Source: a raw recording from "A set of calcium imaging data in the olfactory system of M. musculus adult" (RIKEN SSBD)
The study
In vivo two-photon GCaMP imaging at several stages of the adult mouse olfactory system (sensory neuron cell bodies, their axon terminals in glomeruli, mitral/tufted cells), comparing activity during nasal airflow and during odors at several dilutions.

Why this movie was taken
It is one of many trials collected to compare periodic with continuous airflow; nobody chose it for what it shows. It films olfactory bulb mitral/tufted cells (dendrites in glomeruli, inferred; GCaMP variant not recorded). From file labels: odor "Hex" (hexanoic acid or hexanal) 1:100, periodic airflow, one artificial sniff per 0.6 s. Stimulus times are not recorded; onset near 54 s is inferred from other sampled trials of the series, and offset is unknown. Both panels show the same 509 x 24 µm strip, 0.66 µm per movie pixel. Top: fluorescence, gray, lightly smoothed. Bottom: dF/F against the mean of 47-52 s, 4 µm blur: black no change, red +30%, yellow +80%, white +150% or more, blue -25%, cyan -50%. 207 frames, 0.106 s apart, each the mean of 3 scans, cover 47.0-68.8 s of a 76 s recording. No motion or bleaching correction; detector offset not subtracted; no breathing trace.

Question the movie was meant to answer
Does fluorescence along the strip change around the inferred odor time, where, in which direction, and is any change related to the sniff cycle?

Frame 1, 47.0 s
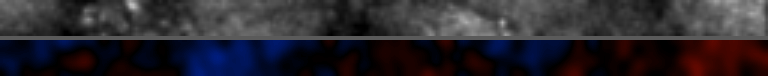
Mitral and tufted cells are the output neurons of the olfactory bulb, and this strip probably crosses their apical dendrites in several glomeruli. In each glomerulus, axons of sensory neurons that share one odorant receptor release glutamate onto these dendrites, while periglomerular and granule cell inhibition shapes the output. Calcium entering during depolarization and spiking brightens GCaMP, which follows with a lag of tenths of a second. Airflow alone can drive sensory neurons, partly through their mechanosensitivity, so in other work these cells often follow the sniff rhythm before any odor. Here air is drawn every 0.6 s, and the trial asks what Hex adds, probably from about 54 s: excitation, suppression or altered sniff coupling.

The system is now in its pre-odor state. Resting GCaMP fluorescence forms broad patches, plausibly glomerular neuropil, separated by dimmer gaps, with a few bright spots that could be dendrites or small cell bodies. Activity is uneven but modest: the patch at one end of the strip sits somewhat above its baseline mean, while a region nearer the opposite end sits below. These domains could be at different sniff phases or fluctuating spontaneously; slight tissue motion or noise could also contribute, and one frame cannot separate these.

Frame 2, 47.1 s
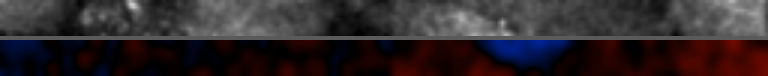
The mitral/tufted dendrites remain in the pre-odor state, and their calcium signal shifts region by region rather than together. The domain that lay below its mean returns to about baseline within 0.1 s, one sixth of a sniff cycle. Meanwhile a compact territory beside the bright patch, already slightly low, falls further, to about -10%, and neuropil on either side of it edges above baseline. The patch at the far end stays raised.

A recovery this quick could be the rising phase of a sniff-driven calcium transient, as airflow-activated sensory axons excite one glomerulus. The neighbouring fall could be GCaMP decaying after that glomerulus's own earlier peak, or local inhibition holding its dendrites down. Separate glomeruli would then occupy different sniff phases. The group of small bright structures between two of the territories holds its position, so the whole field has not moved, but one step may be only flicker. Sniff coupling would need the same regions to repeat this about every 0.6 s.

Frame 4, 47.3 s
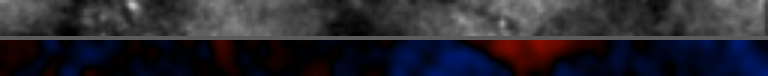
Neighbouring groups of mitral/tufted dendrites now swap activity states, as expected if separate glomeruli follow the sniff at different phases. The compact territory that had fallen climbs from about -10% to +11% in about 0.2 s, a third of a sniff cycle. The bright patch beside it and the far-end patch move the opposite way, from above baseline to about 5% below. The rising territory fills the same wedge it occupied when low, about 65 µm across at its widest in the strip, which fits the cut edge of one glomerulus whose dendrites share one sensory input.

Sensory axons there are probably releasing glutamate in response to airflow, while calcium in the neighbours declines as their drive ends or local inhibition grows. The broad mid-strip patch rises as a unit at 47.2 s and returns within one frame, but the change is only about 6%, so a small transient simply passing its peak could produce it. The coherent reversal makes random noise less likely, but sniff coupling still needs repetition.

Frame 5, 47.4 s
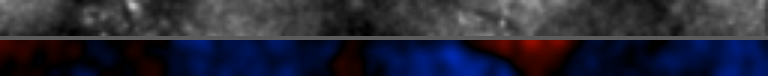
Most of the mitral/tufted dendrites along the strip are now entering a low-calcium phase, while one territory stays active. The broad mid-strip patch falls from near baseline to about 6% below it within 0.1 s, and the bright patch deepens its decline to about 10% below its mean. The far-end patch remains low. The neighbouring territory stays raised by about 10%.

If sniffing drives this, sensory input to most of these glomeruli has probably waned and GCaMP is unloading calcium, with periglomerular inhibition perhaps helping, while the raised territory peaks later. A fall of a few percent across the mid-strip patch is within reach of ordinary GCaMP decay. The raised territory keeps its wedge shape, with an oblique edge against the bright patch, as expected where the strip cuts across the boundary between two neighbouring glomeruli.

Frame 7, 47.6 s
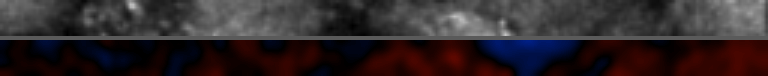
The mitral/tufted dendrites along the strip now reverse as a set, giving the first hint of repetition near the sniff period. The wedge-shaped territory drops from about +9%, through baseline, to -8% in 0.2 s. It was also low at 47.1 s, about one 0.6 s cycle ago. The bright patch beside it and the far-end patch climb back to about 6% above baseline, while the broad mid-strip patch stays low one frame longer, then recovers within 0.1 s.

If sniffing drives this, renewed glutamate release from sensory axons is probably loading calcium into these dendrites at slightly different times, while the wedge's GCaMP decays or its dendrites are inhibited. The wedge keeps much the same outline with opposite sign, which fits one glomerulus. The small bright structure at its border stays in place while the fainter neuropil around it dims with the wedge, so the exchange looks like calcium rather than tissue sliding. One cycle cannot decide whether the sniff paces it.

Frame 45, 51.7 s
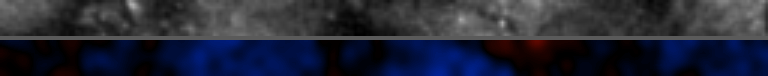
The mitral/tufted network is still in its pre-odor state, but its calcium now repeats at about the sniff period. The wedge territory is raised at 51.0 s, low by 51.2-51.3 s and raised again by 51.6 s, while the adjoining bright patch and the far-end patch run opposite. The broad mid-strip patch lags the bright patch by roughly 0.1 s: lowest near 51.1 s, highest around 51.3-51.4 s, and low again now. Swings are about 8-10% either way, with no sustained rise or fall since 47.6 s.

The broad patch brightens and dims across its whole extent, which fits one or a few glomeruli whose sensory axons are driven by each airflow pulse. The wedge peaks about a quarter second after the bright patch, cycle after cycle, across the same border. In continuous-airflow trials of this same strip the swing is absent from every territory, and in a second periodic trial it returns with the same order, so pulsed airflow is almost certainly what paces it. The clustered bright structures do not move at this rhythm, so tissue movement cannot explain it. Whether airflow acts through mechanosensitive sensory neurons or traces of odor in the air stays open.

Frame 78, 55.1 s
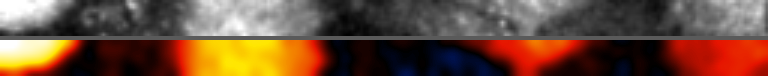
The odor has probably reached the nose, and mitral/tufted dendrites now respond glomerulus by glomerulus with calcium rises well beyond the 8-10% airflow swings. The broad patch leads, rising from 54.5 s to nearly +80% at 54.6-54.7 s, then holding near +70%. The far-end patch and the territory before it climb at 54.6 s, the opposite end at 54.7 s, exceeding +150% in its core by 54.9 s, and the wedge only at 54.9-55.0 s, reaching about +55%.

The domains keep their borders and the gaps stay dim, as expected of separate glomeruli. Staggered onsets within one sniff probably reflect receptor sensitivity and, for the wedge, the late phase it already held in the airflow cycle; inhibition may delay it further.

The far-end patch has since fallen to about +30% and its neighbour to baseline, while the bright patch rose by only about 20% and briefly. The broad patch and opposite end have barely declined. With one sniff elapsed, the falls could be troughs between sniffs rather than the end of a response.

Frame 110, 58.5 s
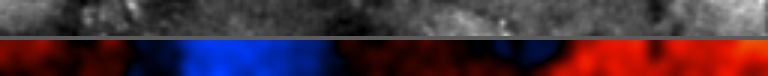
The mitral/tufted network has moved from a broad first response to opposite states in different glomeruli. Dendrites in the far-end patch and its neighbour load calcium with each sniff, seven times since 54.6 s: from a trough near +10% at 58.1 s they jump to about +65% by 58.3 s, then sink to about +30%. Far-end peaks have hardly weakened, and the neighbour's have grown from about +40%. Fast loading and slower unloading fit a burst of sensory glutamate per odor-laden air pulse, followed by GCaMP decay. These transients come about 0.1 s earlier in the sniff cycle than the same dendrites' pre-odor swings, as if odor excites their sensory neurons sooner or faster than airflow alone does.

The broad patch, which led the response, crosses baseline near 56.2-56.6 s and is now about 12-20% below its mean, with its swing roughly halved but not lost. Receptor adaptation, periglomerular or granule inhibition, or presynaptic inhibition of sensory axons could each reduce its drive; in other work, suppressed mitral/tufted calcium was nearly always matched by suppressed glutamate input (PMC8059884), which favours a loss of drive. In continuous-airflow trials the same patch keeps following every Hex pulse, so its suppression depends on how the odor is delivered.

The opposite end has decayed to about +10%, and the wedge swings weakly around or below baseline. Odor offset is unknown, but the continuing transients suggest odor is still arriving.

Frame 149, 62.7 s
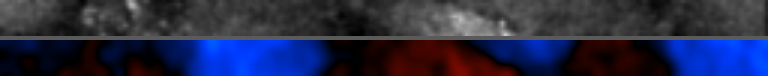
The mitral/tufted dendrites have left the odor-excited state all at once, which suggests that the odor ended. The far-end patch and its neighbour complete ten sniff transients, the last a full-sized peak of about +55-65% at 60.1 s, and the next never comes. Far-end calcium then decays through baseline near 60.6-60.7 s and stays 20-25% below its mean through a whole sniff cycle. The neighbour settles near baseline with only a weak swing, so these two probably belong to different glomeruli despite responding together. In the broad patch, already suppressed by about 15-20%, calcium falls further as the transients stop, to about -29% at 61.0-61.7 s, then rises slightly to between -20 and -25%; the last traces of odor drive there have probably gone too. The opposite end returns to baseline by about 60.2 s.

So abrupt a stop after a full response fits loss of stimulus better than gradual adaptation. Receptor desensitization, lingering inhibition, or presynaptic inhibition of sensory axons could hold the two patches down afterwards. Bleaching fits poorly, because the neighbour has not fallen below baseline.

The bright patch has kept its sniff rhythm throughout, and the wedge, weak during the odor, alternates with it again from about 61 s, while both suppressed patches show only slight swings. Air pulses are therefore still arriving; what is missing is the response of these two glomeruli to them.

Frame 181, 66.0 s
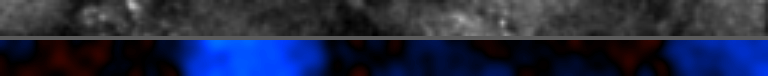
The far-end mitral/tufted dendrites are partly escaping suppression and following the sniff again. Their calcium, about 20-25% below its mean with barely a swing at 62.7 s, now swings within one cycle: near -19% at 65.3-65.4 s, up to about -7% by 65.6 s, then back to around -18%. The rise roughly coincides with those in the neighbour and the bright patch, while the wedge peaks later, at 65.8-65.9 s, much as before odor. Airflow-driven glutamate release is therefore probably reaching these dendrites again as adaptation or inhibition wears off. A partial rebound also argues against bleaching in this patch.

The broad patch has not recovered, staying near -25% throughout the cycle with almost no swing. It led the odor response, so its sensory neurons may be sensitive to Hex and slow to regain airflow drive, or traces of odor may still adapt them. Lasting glomerular inhibition is equally possible; calcium in the output dendrites alone cannot distinguish these.

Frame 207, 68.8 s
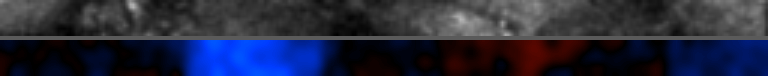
The far-end mitral/tufted dendrites have regained more of their airflow response, while the broad patch remains suppressed about 14 s after the inferred odor onset. Far-end calcium climbs from about -13% at 68.4 s to baseline by 68.6-68.7 s, then slips to about -7%; its peak was only about -7% at 65.6 s. The swing is now nearly as large as before odor, on a mean still below baseline, as expected if sensory glutamate release is returning while adaptation or inhibition fades.

The bright patch rises with the far end, to about +10%, and the wedge peaks about 0.3 s away, at 68.3 s. Their alternation has the same order and border as before odor, so these glomeruli keep their airflow timing and were little affected by Hex in the long run.

The broad patch stays near -23% without a clear swing. Its deficit is larger than the 8% swing it has lost, so steady calcium has gone as well. Resting fluorescence of this patch is higher in periodic than in continuous-airflow trials before odor, and similar in both after it, which suggests that pulsed air had been raising its tonic calcium too. Hex thus appears to leave a lasting, glomerulus-specific loss of airflow drive, whether through its sensory axons or local inhibition.

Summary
In each glomerulus, sensory axons sharing one receptor excite mitral/tufted dendrites, and local inhibition shapes their output. GCaMP reports the resulting calcium with a lag. From 47 to 54 s, several territories swing about 8-10% around their means with a 0.60 s period. The broad patch lags the bright patch by about 0.1 s and the wedge by about 0.25 s. From about 54.5 s, the broad patch rises abruptly to nearly +80%. The far end, its neighbour, the opposite end and the wedge follow within about half a second, with some dendrites exceeding +150%.

The glomeruli then diverge. The far end and its neighbour fire ten transients, one per sniff, until 60.1 s. The opposite end decays over about 5 s and the wedge answers essentially once. The broad patch falls below baseline from about 56.6 s and drops again, to about -29%, when the transients stop. That abrupt stop near 60.2-60.7 s suggests the odor lasted about 6 s. Afterwards the far end sits 20-25% below its mean and regains its sniff swing by 68.8 s; the broad patch stays near -25%. Receptor adaptation, presynaptic inhibition or glomerular inhibition could explain these losses.

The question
The movie largely answers this. Change around the inferred odor time is clear: the dendrites in several territories brighten between 54.5 and 55.1 s, far beyond their airflow swings, while the gaps stay dim. Direction later depends on glomerulus. At 58.5 s the far end is excited and the broad patch suppressed by 12-20%; at 62.7 s both are suppressed; at 68.8 s the far end has nearly recovered. The change is tied to the sniff cycle: the pre-odor swing and the far-end transients both repeat every 0.60 s. The pre-odor swing is absent in two continuous-airflow trials of the same strip and present in a second periodic trial, and landmarks do not move with it, so pulsed airflow drives it. During odor, sniff-period pulses also appear under continuous airflow, where the odor itself may be pulsed. Exact sniff phase cannot be established without a breathing trace. The response recurs in all four trials, but attributing it to Hex still needs recorded stimulus times and blank trials.

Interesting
1. The broad patch switches from the earliest excitation to suppression lasting at least 12 s, in two steps, and its airflow swing is nearly lost. Under continuous airflow it keeps following each Hex pulse at about +35%, then falls below baseline only when the pulses stop. Its sensory neurons therefore need not be adapted to Hex as such; periodic air may recruit more adaptation or inhibition. The difference holds in two trials each; the mechanism is a guess. In other work, suppressed mitral/tufted calcium mostly follows reduced glutamate input (PMC8059884). Imaging its axon terminals, and blocking GABA-B receptors, would help, alongside dilution series and blank trials.

2. During odor, far-end transients come about 0.1 s earlier in the sniff than its airflow swing, while the bright patch keeps its phase; the second periodic trial shows the same. Odor may advance timing by exciting sensory neurons faster than air does. I am fairly sure of the shift. Its dependence on odor dilution would test whether phase carries odor information. After odor, the far end regains its sniff swing while its mean is still below baseline.

3. The wedge and bright patch alternate before odor and again after it, with peaks about 0.25 s apart across a fixed border. They could be glomeruli with different airflow latencies, or linked by lateral inhibition. I am confident of the alternation, not of its cause. Changing the sniff period would separate a fixed latency from a fixed phase.

